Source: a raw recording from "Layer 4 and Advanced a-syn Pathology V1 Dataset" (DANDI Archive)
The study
The authors injected alpha-synuclein preformed fibrils, which seed Lewy-like aggregates, into mouse primary visual cortex (V1) and imaged neuronal calcium there in vivo, in layer 4 (Scnn1a-Cre:GCaMP8s mice, 3-6 months after injection) and at an advanced stage of pathology (Thy1-jRGECO1a mice).

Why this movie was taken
It is one of many recordings collected to follow V1 activity over months. This is a live Scnn1a-Cre:GCaMP8s mouse, 5 months after injection; the file does not say whether it got fibrils or was a control. The run is labelled DG, read as drifting gratings; stimulus times are not stored. Two-photon imaging of GCaMP8s, targeted mainly to layer 4 excitatory neurons; it brightens when they fire and does not label aggregates. Left: fluorescence, fixed contrast. Right: same field, dF/F against each pixel's 30th percentile in this clip, 0% (black) to +146% (white); fine speckle is noise, embossed edges are tissue motion. Excerpt of raw frames 27-626 of 1500 (10 Hz), 4 averaged per frame: 150 frames, 0.4 s apart, 0-59.6 s. Frames were rigidly aligned and smoothed; bleaching was not corrected. Spatial scale not recorded; the picture may be rotated or mirrored.

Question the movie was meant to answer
Which labelled V1 cells change in fluorescence during a visual stimulation run, when, and how are these changes distributed over the field?

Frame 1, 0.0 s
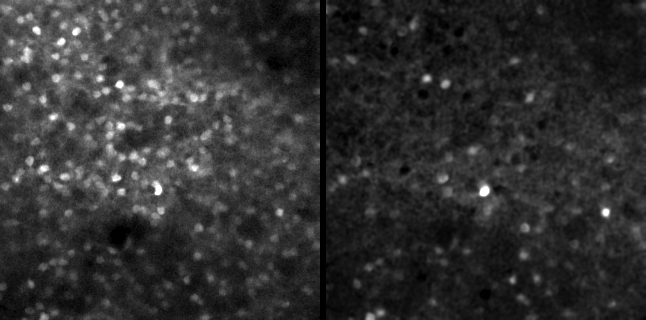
The labelled cells are mainly layer 4 excitatory neurons of mouse primary visual cortex, packed among a dimmer mesh of dendrites and axons. Layer 4 is a main target of visual thalamic input, which these cells combine with local excitation and inhibition before passing it on, largely to layer 2/3. In mouse V1 many are tuned to grating orientation or direction, and neighbours often differ in preference, so each grating should recruit a sparse, scattered subset. Spikes open calcium channels, and calcium entering the soma brightens GCaMP8s within tens of milliseconds and fades more slowly, so each 0.4 s frame pools the spikes of a short burst. The run can show who responds, and when; fibril-seeded aggregates might alter this, but they are unlabelled and this animal's treatment is unknown.

At the start the population is sparsely active. Of hundreds of visible somata, one near the centre and one far to its side are strongly above baseline, with a neighbouring pair and scattered others moderately raised. Several round somata sit at or below their own baseline, so they are probably quiet. The faint lift in neuropil could be diffuse activity or uncorrected bleaching. The unlabelled dark gaps are probably blood vessels. Without stimulus times, none of this can yet be called visually evoked.

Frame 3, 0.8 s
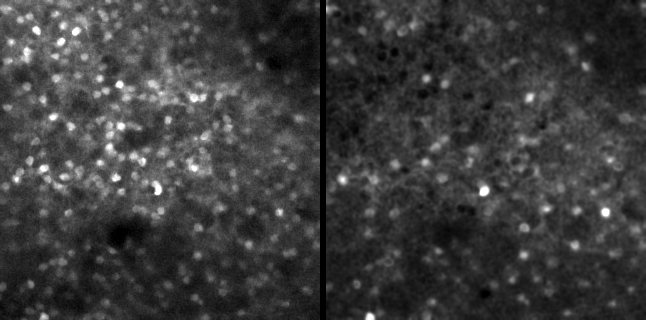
A broader but still sparse set of neurons joins in, mostly in the second half of this interval. Somata scattered across the field brighten, including one at the left edge and several across the opposite half, and a neuron at the bottom edge climbs to rival the two strongest cells. One cell beyond the centre had already begun to rise by 0.4 s and climbs further, as expected if continued spiking adds calcium faster than it is cleared. The two strongest cells stay bright, while the neighbouring pair fades slightly, so the active set is changing rather than scaling up together.

Neuropil also rises through the centre and far side, outlining round somata that remain near baseline. Bleaching can only dim the signal, so it cannot explain this rise; shared activity in dendrites and local axons probably contributes, with some out-of-focus somatic light. The near-coincident recruitment would fit a grating onset driving tuned cells, but a spontaneous or arousal-related network event could look similar. Because quiet somata keep their pattern, a change of focal depth is a weaker explanation.

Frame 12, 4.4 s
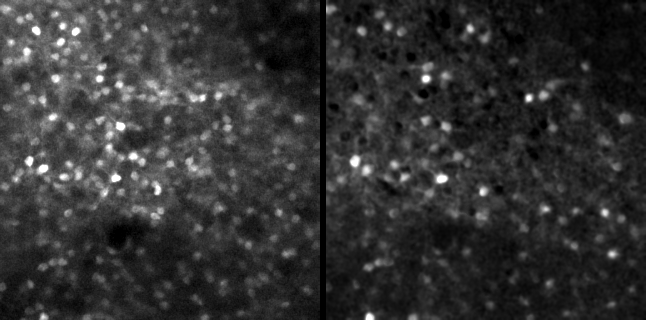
The active ensemble turns over, while the activity shared through the neuropil swells and then subsides. Neuropil is raised across the centre and far side until about 2.4 s, alongside a first group of somata that includes the left-edge cell and several cells left of centre. It has fallen by 3.2 s and is lower still at 4.4 s, too soon after a rise for bleaching to explain, so summed dendritic and axonal activity has probably declined.

Somatic firing does not simply follow. The left-edge cell and the initially strongest central cell fade, while a soma near the latter climbs from 1.6 s and stays bright, and an adjacent pair on the left brightens sharply only by 4.4 s. One cell right of centre peaks near 3.2 s; another nearby stays high throughout. Such opposite courses among close neighbours argue against a focal shift as the main cause. They fit differently tuned cells following a changing or drifting grating, but spontaneous ensemble switching remains possible.

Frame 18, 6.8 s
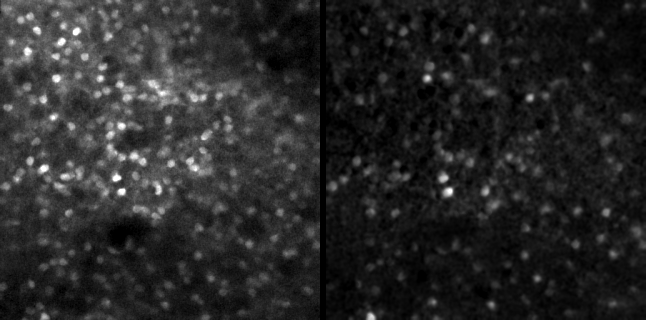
The ensemble winds down, with most of the bright cells losing calcium while one small site is newly recruited. The left pair stays high at 4.8 s, drops by 5.2 s and tapers to modest levels by 6.8 s. A pair left of centre fades by 5.6 s, and two bright cells on the far side dim too. GCaMP8s generally decays within several hundred milliseconds after brief firing, so a fall lasting about two seconds probably means that spiking thins out rather than stops at once. The bottom-edge cell stays bright, so it probably keeps firing.

Against this decline, a soma touching the bright cell left of centre appears by 5.6 s and climbs until it outshines its fading neighbour, a handover that differently tuned neighbours could produce. Several cells beside the nearby dark gap rise weakly from 5.6 s, when the tissue slips sideways by a fraction of a pixel, so these small changes may be movement. Neuropil lifts briefly at 6.4 s and ends lower, so shared input or local activity has probably waned, perhaps between gratings.

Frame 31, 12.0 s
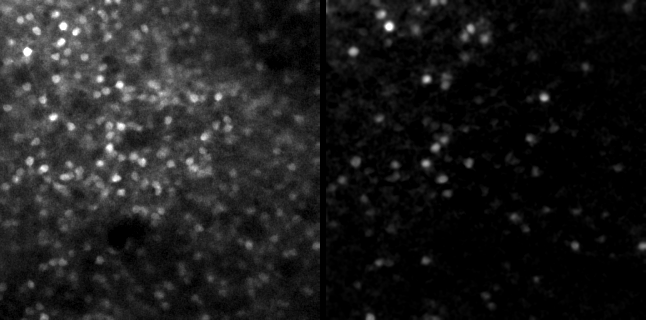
A new wave of activity sweeps the network, and it begins in the neuropil. The previous ensemble keeps fading to 7.6 s; neuropil, lowest near 7.2 s, has risen across most of the field by 8.0 to 8.4 s, with only a few somata clearly joining. One cell in the upper left quadrant starts with it and flares by 8.8 s. A second neuropil swell follows at 10.4 to 10.8 s, and with it a cluster near the upper left corner and three somata beside the central dark gap come on together, then a cell right of centre by 10.8 s. At 8 s, shared input or weak, widespread firing leads strong spiking by less than a second, as a new or drifting grating could cause, though arousal could too.

A close neighbour of the flaring cell, bright at 6.8 s and dim at 9.6 s, fires again by 10.8 s, so the ensembles share members. The earlier handover cell dips to 7.6 s, rebounds with the surge at 8.8 s and then fades.

By 12.0 s neuropil has dropped by about a tenth while many somata stay raised. Quiet cells keep their pattern, so a real fall in shared activity is likely, although a field-wide optical change could add to it.

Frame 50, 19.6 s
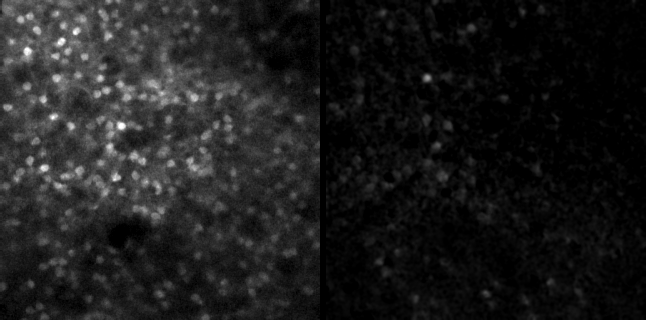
The ensemble unwinds, and a much sparser set then fires, some of it made of the same neurons. Most somata lose calcium by 14.4 s, though the upper-left corner cells fade more slowly. By 15.6 s one neuron in the upper left quadrant, active at 12.0 s but nearly silent at 14.4 s, flares strongly. A cell near the lower left brightens with it and one along the bottom follows by 16.4 s, both only weakly raised before. The first fades through 18.8 s and partly recovers by 19.6 s as the whole field lifts a little, so it has probably fired in separate bouts. Its nearby co-active cells at 12.0 s mostly stay dim, as expected if neighbours differ in tuning, although spontaneous bursting would also fit.

Neuropil rises and falls twice, up at 13.2 to 13.6 s and again at 15.6 to 17.6 s, with lulls near 14.8 and 18.8 s. Two cycles about 4 s long hint at a paced input, though two are too few to tell. Embossed edges at 16.0 s show the tissue sliding sideways by a fraction of a pixel, which distorts cell outlines but cannot make the whole field swell.

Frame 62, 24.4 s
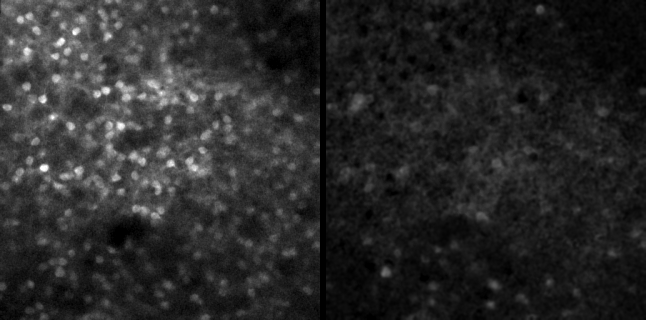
The network quiets almost completely and then reactivates across its neuropil, with only a few somata joining. The upper-left-quadrant neuron that had fired in bouts loses calcium by 21.2 s, while a small cluster near the left edge brightens by 20.4 s with a modest neuropil rise at 20.8 s, fades, and is raised again at 24.4 s.

At 22.8 s nearly every pixel falls below baseline together, including somata that had seemed quiet. Tissue slides slightly sideways at 22.0 s, but the pattern of cells is unchanged in the lull, so a focal shift is unlikely. Quiet somata dim along with the neuropil, which suggests that lower light or vascular absorption may add to a real lull.

By 24.4 s neuropil has risen by about a third across the field, leaving quiet somata dark against it. A lower-left neuron, faintly visible at 23.6 s, peaks at 24.0 s, slightly before the neuropil, and scattered others join, so shared signal does not lead every cell. The surges near 20.8 and 24.4 s again lie about 4 s apart, as regularly paced input would produce, although spontaneous waves could too.

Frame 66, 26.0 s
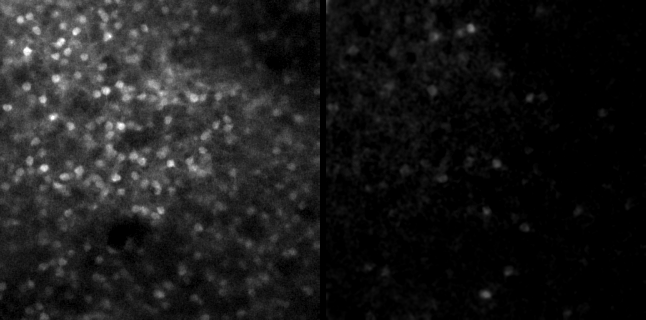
The shared activity in the neuropil does not last, and a few neurons stay active as a new, sparse set replaces much of the earlier one. The left-edge cluster loses calcium by 25.6 s and the lower-left neuron is nearly back to baseline by 26.0 s. A soma just right of centre appears by 24.8 s, peaks at 25.2 s and is still raised at 26.0 s, so it probably keeps firing. Near the bottom edge, one cell fades while a close neighbour appears by 25.6 s and brightens, another handover that differing tuning could produce. Somata near the top edge also emerge at 25.6 s, and the brightest strengthens by 26.0 s.

Neuropil declines earlier on the far side and in the lower field, while the upper left is still rising at 25.6 s; then the whole field drops by about an eighth within 0.4 s. Activity therefore seems to leave the far side first and the upper left last, as it would if input swept across the visual map or a wave crossed the cortex. The edges embossed at 25.2 s come from a small sideways slip. Cells keep their pattern through the drop, so a focal shift is unlikely, though a change in light or vascular absorption remains possible.

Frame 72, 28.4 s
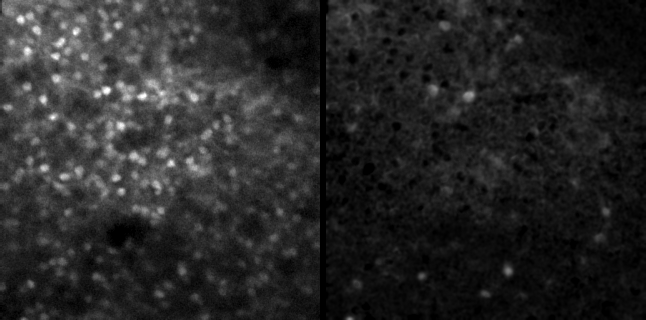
The network goes from a near-dark lull to renewed activity, with neuropil and selected neurons rising together. After the almost field-wide low at 26.4 s, neuropil is already up by about an eighth at 26.8 s, first in the upper field, as a soma near the top brightens. By 27.2 s cells near the bottom edge and a pair just above the large dark gap are bright, with a neuron below and left of the gap, and two adjacent somata near the top strengthen by 27.6 s. The bottom-edge cell that was dim at 26.0 s now outshines its neighbour, reversing their earlier ranking. The pair by the gap fades from 28.0 s, while a soma above the centre starts up and strengthens by 28.4 s, so recruitment is staggered.

Neuropil continues to fill in to 28.4 s. Many upper-left somata look dark against it; these are probably quiet cells standing at baseline within raised neuropil, with their edges blurred by sideways movement, rather than cells lost from focus. A grating onset could drive such staggered firing, but so could spontaneous activity.

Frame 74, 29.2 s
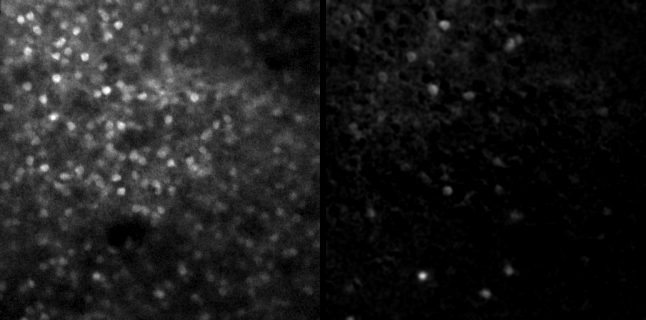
The surge ends within about 0.8 s, while a few neurons keep firing and one starts up strongly again. Neuropil thins from 28.8 s and is almost black across the far side and lower field by 29.2 s, but lingers in the upper left. This repeats the order seen at 26.0 s, with the upper left last to fall, so the surge probably crosses the tissue rather than switching off everywhere at once. The embossed edges are sideways movement of less than a pixel and do not account for it.

Against that drop, a neuron below and left of the large dark gap, active around 28.0 s and weak at 28.4 s, climbs to the brightest cell in the field, so it is probably spiking hard. The soma above the centre fades from 28.8 s while its close neighbour holds, another divergence expected if tuning differs. A soma above the gap also strengthens at 28.8 s, and one in the upper left quadrant emerges at 29.2 s. The brighter of the two bottom-edge neighbours weakens, leaving them nearly matched. A grating response or spontaneous bursting could produce this turnover.

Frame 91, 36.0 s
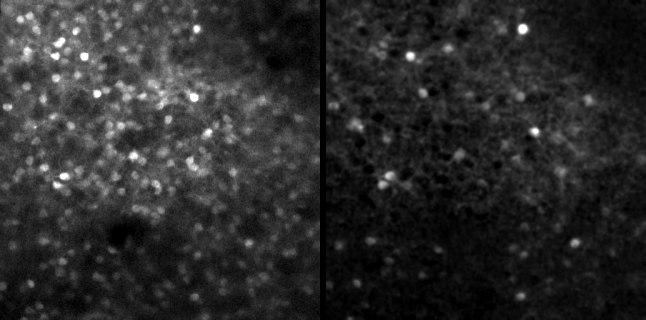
A few neurons fire persistently while activity in the surrounding network falls away and returns twice. The upper-left-quadrant soma that emerged at 29.2 s is strong by 30.0 s, and one near the top edge switches on by 31.2 to 31.6 s, when nearly everything else is at its lowest. Both are still bright at 36.0 s, though both dip with the lulls. GCaMP8s would fade well within that time, so they probably keep spiking or burst repeatedly; strong tuning to an ongoing grating or intrinsic bursting could explain this.

The previously brightest neuron, below the large dark gap, fades by 31.6 s. A lower-left group joins from 32.0 s and peaks near 33.6 s, with a cell right of centre, as neuropil refills. Neuropil is low again from 34.0 to 34.8 s, yet several of these cells persist. It then recovers from the far side and lower field, and by 36.0 s surges most broadly, with another soma right of centre and an adjacent left pair newly bright; this is not the pair active at 4.8 s but different cells nearby. The returns near 33 and 36 s could follow gratings, arousal or spontaneous waves. Embossed edges show sideways slips, but the pattern of cells is unchanged, so focal shifts are unlikely to make these swings.

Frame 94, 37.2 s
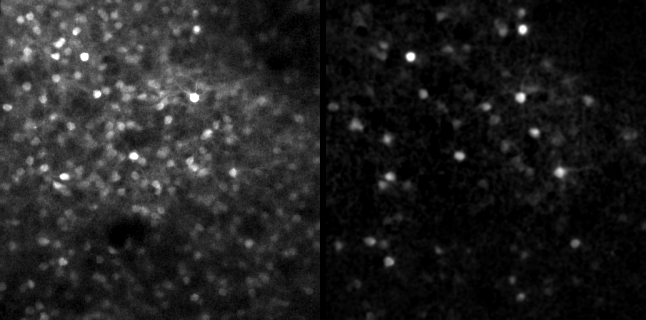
The shared surge gives way to sparse, staggered firing. Neuropil stays raised at 36.4 s and drops across most of the field by 36.8 s, while a central soma that was weak at 36.0 s brightens sharply by 36.4 s and then slowly fades. A neuron toward the far side climbs until 36.8 s, and a thin process beside it lights up too. This is probably one of its own dendrites or its axon taking in calcium as spikes travel along it. A soma above and right of centre strengthens only by 37.2 s, and a lower-left cell emerges from 36.8 s. The soma right of centre and one member of the left pair fade, while the two persistent upper cells stay bright.

Brief shared input could trigger spiking that tuning and local excitation then prolong in a few cells. Cells keep their places and pattern throughout, so a real neuropil decline is likely, although part of it could still be a field-wide change in light or absorption.

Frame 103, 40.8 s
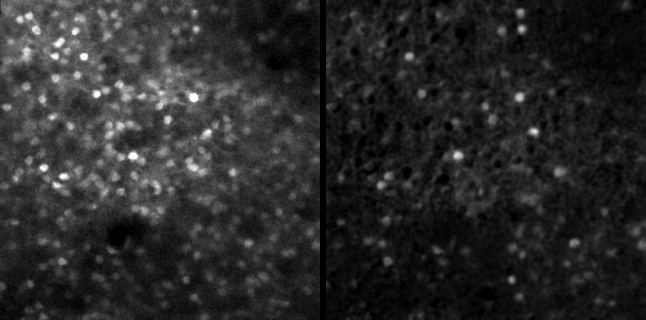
The active ensemble loses calcium and the whole network sinks into a lull, then shared activity returns around a depleted set of neurons. The soma above and right of centre and the far-side neuron peak near 37.6 s, with fine processes lit beside both, probably their own neurites carrying spike-driven calcium. Both then weaken. The two persistent upper somata, active for several seconds, also fade stepwise from 38.4 s, so their firing is probably thinning out.

By 38.8 to 39.2 s almost the entire field is below baseline, as at 22.8 s, yet somata stay in view and the large dark gap barely changes. A focal shift is therefore unconvincing; low neuropil activity, vascular absorption or dimmer light could contribute.

Neuropil recovers from 39.6 s, first on the far side and in the lower field and last in the upper left, and is widely raised by 40.8 s. The central soma rebrightens, and a cell near the bottom edge strengthens, probably through renewed spiking. Dark somata in the upper left are probably quiet cells that stay at baseline as the neuropil around them rises, and the embossed edges reflect a small sideways slip.

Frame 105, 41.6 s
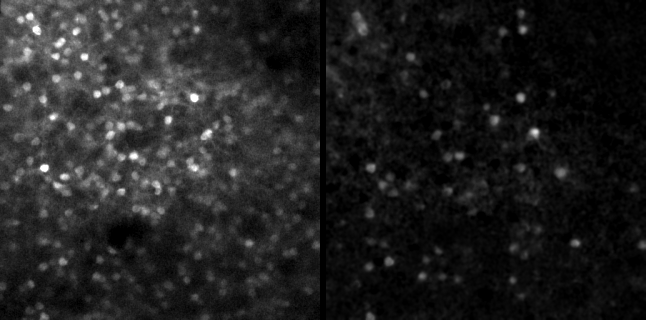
The shared activity falls away again within about 0.8 s, while firing passes between close neighbours. The central soma that had rebrightened loses much of its calcium by 41.6 s, and the cell touching it stays weakly raised until the two are nearly matched. Above the centre, one soma strengthens as its neighbour fades. A lower-left soma switches on only by 41.6 s, with a few weaker cells toward the bottom edge, while the bottom-edge cell bright at 40.8 s dims. A brightly firing neuron right of centre persists, and a faint process beside it is probably its own neurite. These opposite courses fit differing tuning or local competition, though spontaneous turnover would look similar.

Neuropil drops on the far side first and holds up longer in the upper left, the same order as its rise. As it falls, the quiet somata no longer stand out dark against it. An elongated signal near the upper left corner outlines what are probably two adjacent somata with raised calcium.

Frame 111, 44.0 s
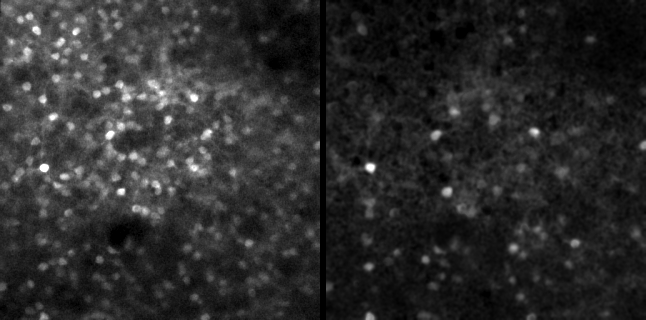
The network passes through another lull and then recruits a largely different ensemble. By 42.4 s neuropil is nearly black everywhere, while the soma above and right of centre and several others hold fading calcium. Somata stay in view, so reduced shared activity is plausible, though dimmer light or vascular absorption could add to it.

A neuron on the left, almost back to baseline at 42.4 s, leads the recovery at 42.8 s and becomes the brightest cell by 44.0 s. By 43.2 s three more strengthen around the central dark gap: one at its left margin, one above and one below. Neuropil rises with them near the centre and in the lower field and far side, reaching the upper left last, at 44.0 s. Renewed input, from a grating or spontaneous, could drive this. The persistent neuron right of centre spans both ensembles. Dark spots in the upper left at 44.0 s are mostly quiet somata left behind by the rising neuropil.

The elongated corner signal outlasts the lull and fades gradually, as calcium in adjacent somata would.

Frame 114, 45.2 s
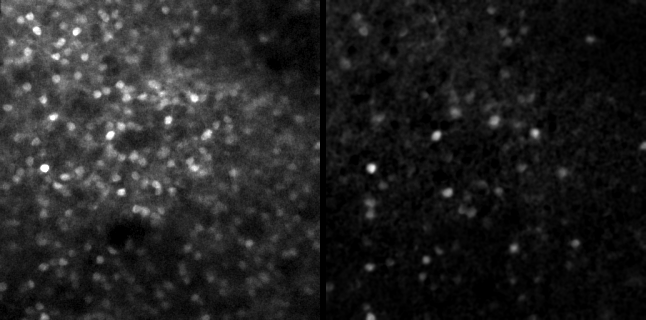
The recruited ensemble outlasts the shared activity that accompanied it. Neuropil stays raised through 44.8 s, most clearly above the central dark gap, then falls across most of the field by 45.2 s. The brightest left neuron and the soma at the gap's left margin barely fade. Because GCaMP8s should lose much of its signal within this time after a brief burst, both are probably still spiking, although the left cell is near the display ceiling, which could hide a small decline.

Other members diverge. A soma above and right of the gap, weak at 44.0 s, strengthens through 45.2 s, while the one directly above the gap peaks at 44.4 s and then dims. The cell below and the persistent neuron right of centre weaken only modestly. Differing tuning or local excitation could sustain some cells as common input wanes. The pattern of quiet cells does not change, so movement is unlikely to explain the neuropil drop, and a general dimming would have lowered the sustained cells as well.

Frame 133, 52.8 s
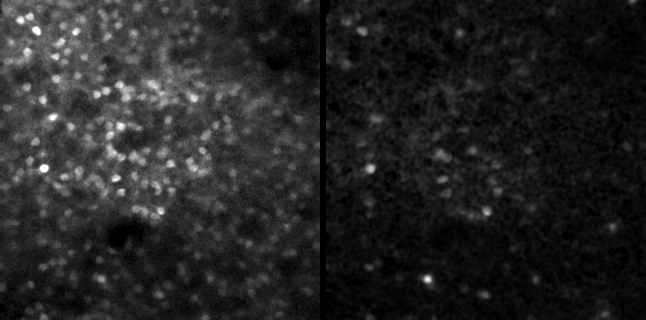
The central ensemble loses its calcium during another lull, and a new, staggered set of neurons forms around one persistent cell. The somata at the left margin of the central dark gap and below it fade through 47.6 s, so their spiking has probably thinned out. The bright left neuron dips at that low but rebounds from 48.8 s to a new peak near 50.0 s. Because somata stay in view and even this cell dims with the neuropil, reduced light or vascular absorption may deepen a real lull.

By 48.8 s, as neuropil lifts modestly, a close neighbour of the margin soma is bright, along with cells right of centre and a cluster above the large dark gap. The brightest of these fades by 50.4 s, while the cell touching it stays raised. An upper-left-quadrant neuron peaks at 49.6 s. By 52.4 s a neuron below the large gap is brightest; it touches the one prominent at 29.2 s but is a different cell. One soma in the cluster has also become active. Differing tuning or spontaneous bursting could produce these handovers. Neuropil returns again by 52.8 s, about 4 s after its last rise; the tissue slips sideways at 51.6 s, which does not explain a field-wide lift.

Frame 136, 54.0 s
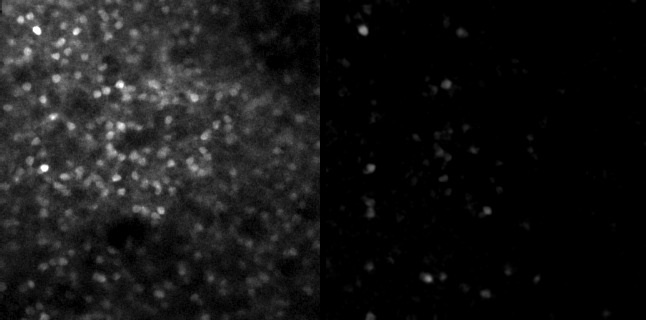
The network drops into another lull, while a few neurons take up calcium against the trend. Neuropil falls first on the far side, by 53.2 s, then across the rest, and is nearly black by 54.0 s. The neuron below the large dark gap loses much of its calcium within 0.8 s, and the far-side cell vanishes by 53.6 s, so their bursts have probably ended. The left neuron and the soma above the large gap fade more slowly.

A soma in the upper left quadrant, nearly silent at 52.8 s, climbs to 53.6 s and stays bright, and one near the upper left corner strengthens too. Dimmer light or vascular absorption would lower these cells as well, so their rise probably reflects new spiking, driven by tuned input or spontaneous bursting.

The raw image dims overall but somata stay in view, so part of the field-wide fall may be optical. Some cells become lopsided by 54.0 s, suggesting that slight motion also contributes, particularly to the weak signals that emerge below the left neuron.

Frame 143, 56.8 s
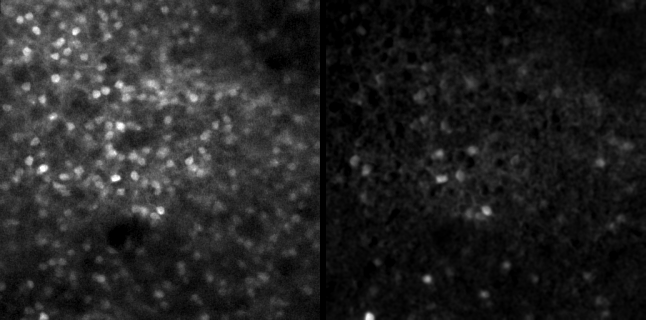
A staggered handover begins around the central dark gap during the lull, and broad shared activity returns only afterwards. A soma at the gap's left margin, weak at 54.0 s, flares by 54.8 s and then loses calcium slowly. A cell below it strengthens by 56.0 s and matches or outshines it by 56.8 s, joined by a close neighbour from 56.4 s. These are not the margin and lower cells active at 44.0 s but close neighbours of them, so different cells of the same small patch take turns, as expected if neighbours differ in tuning. A bottom-edge neuron appears by 55.2 s and climbs to the brightest in the field, so it is probably spiking repeatedly.

The two upper-left cells that rose against the lull fade, so their firing has probably thinned out. The left neuron also dims, and an adjacent cell overtakes it.

Neuropil stirs faintly at 54.8 s, is nearly black at 56.0 s, then refills from the far side at 56.4 s and across most of the field by 56.8 s, with the upper left still lagging. The dark upper-left somata are quiet cells seen against the returning neuropil, so this is a surge entering from one side rather than a change of focus.

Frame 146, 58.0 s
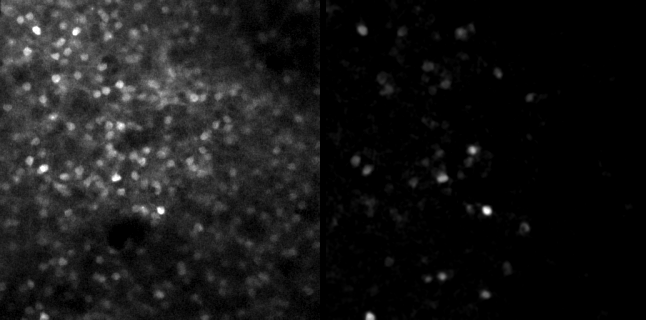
The shared surge collapses within about 1.2 s while selected neurons fire harder. A soma at the upper right margin of the large dark gap, moderately raised at 56.8 s, jumps to the brightest in the field by 57.2 s and stays there, with a small signal beside it that may be a neurite or a weakly active neighbour. A cell below and right of the central gap climbs through 57.6 s, as one near the upper left corner strengthens. By 57.6 s others appear near the top edge and right of centre, so recruitment is staggered.

Other cells fade, including a far-side neuron and one of the neighbours below the central gap. Near the bottom, one cell weakens as the soma beside it brightens, another handover that differing tuning or spontaneous bursting could produce.

Neuropil drops first on the far side and last toward the left, and is nearly black everywhere by 58.0 s. As it falls, weak, ring-like somata stand out in the upper left, perhaps cells with slightly raised calcium that the brighter neuropil had hidden. The pattern of cells is otherwise stable, so a focal shift is unlikely.

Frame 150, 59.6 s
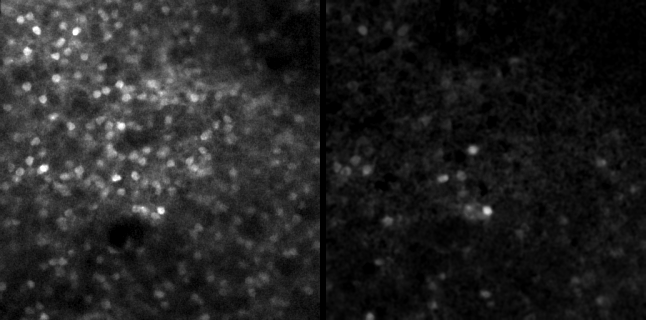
The network passes through one more deep lull, carried by a few persistent neurons, before shared activity abruptly returns. By 58.4 s neuropil and most weak somata, including the ring-like cells, have dropped out, and the field stays nearly black through 58.8 s. The soma at the large gap's upper right margin remains brightest and dims only modestly by 59.2 s, so it is probably still spiking. The cell below and right of the central gap and one left of it also hold, while the upper-left-corner and bottom-edge neurons fade.

At 59.6 s neuropil refills widely, most strongly in the lower field and far side. Neighbours beside the brightest soma, barely raised at 59.2 s, light up, as do cells near the left edge, perhaps through shared input or local excitation. Dark somata appear again where quiet cells stay at baseline.

Over the whole minute, scattered subsets of layer 4 neurons fire in overlapping turns, most of all in the first seconds, while field-wide surges recur about every 4 s from about 13 s onward. Such a steady rhythm suggests a paced visual input, but without stimulus times neither surges nor cells can be assigned to particular gratings.

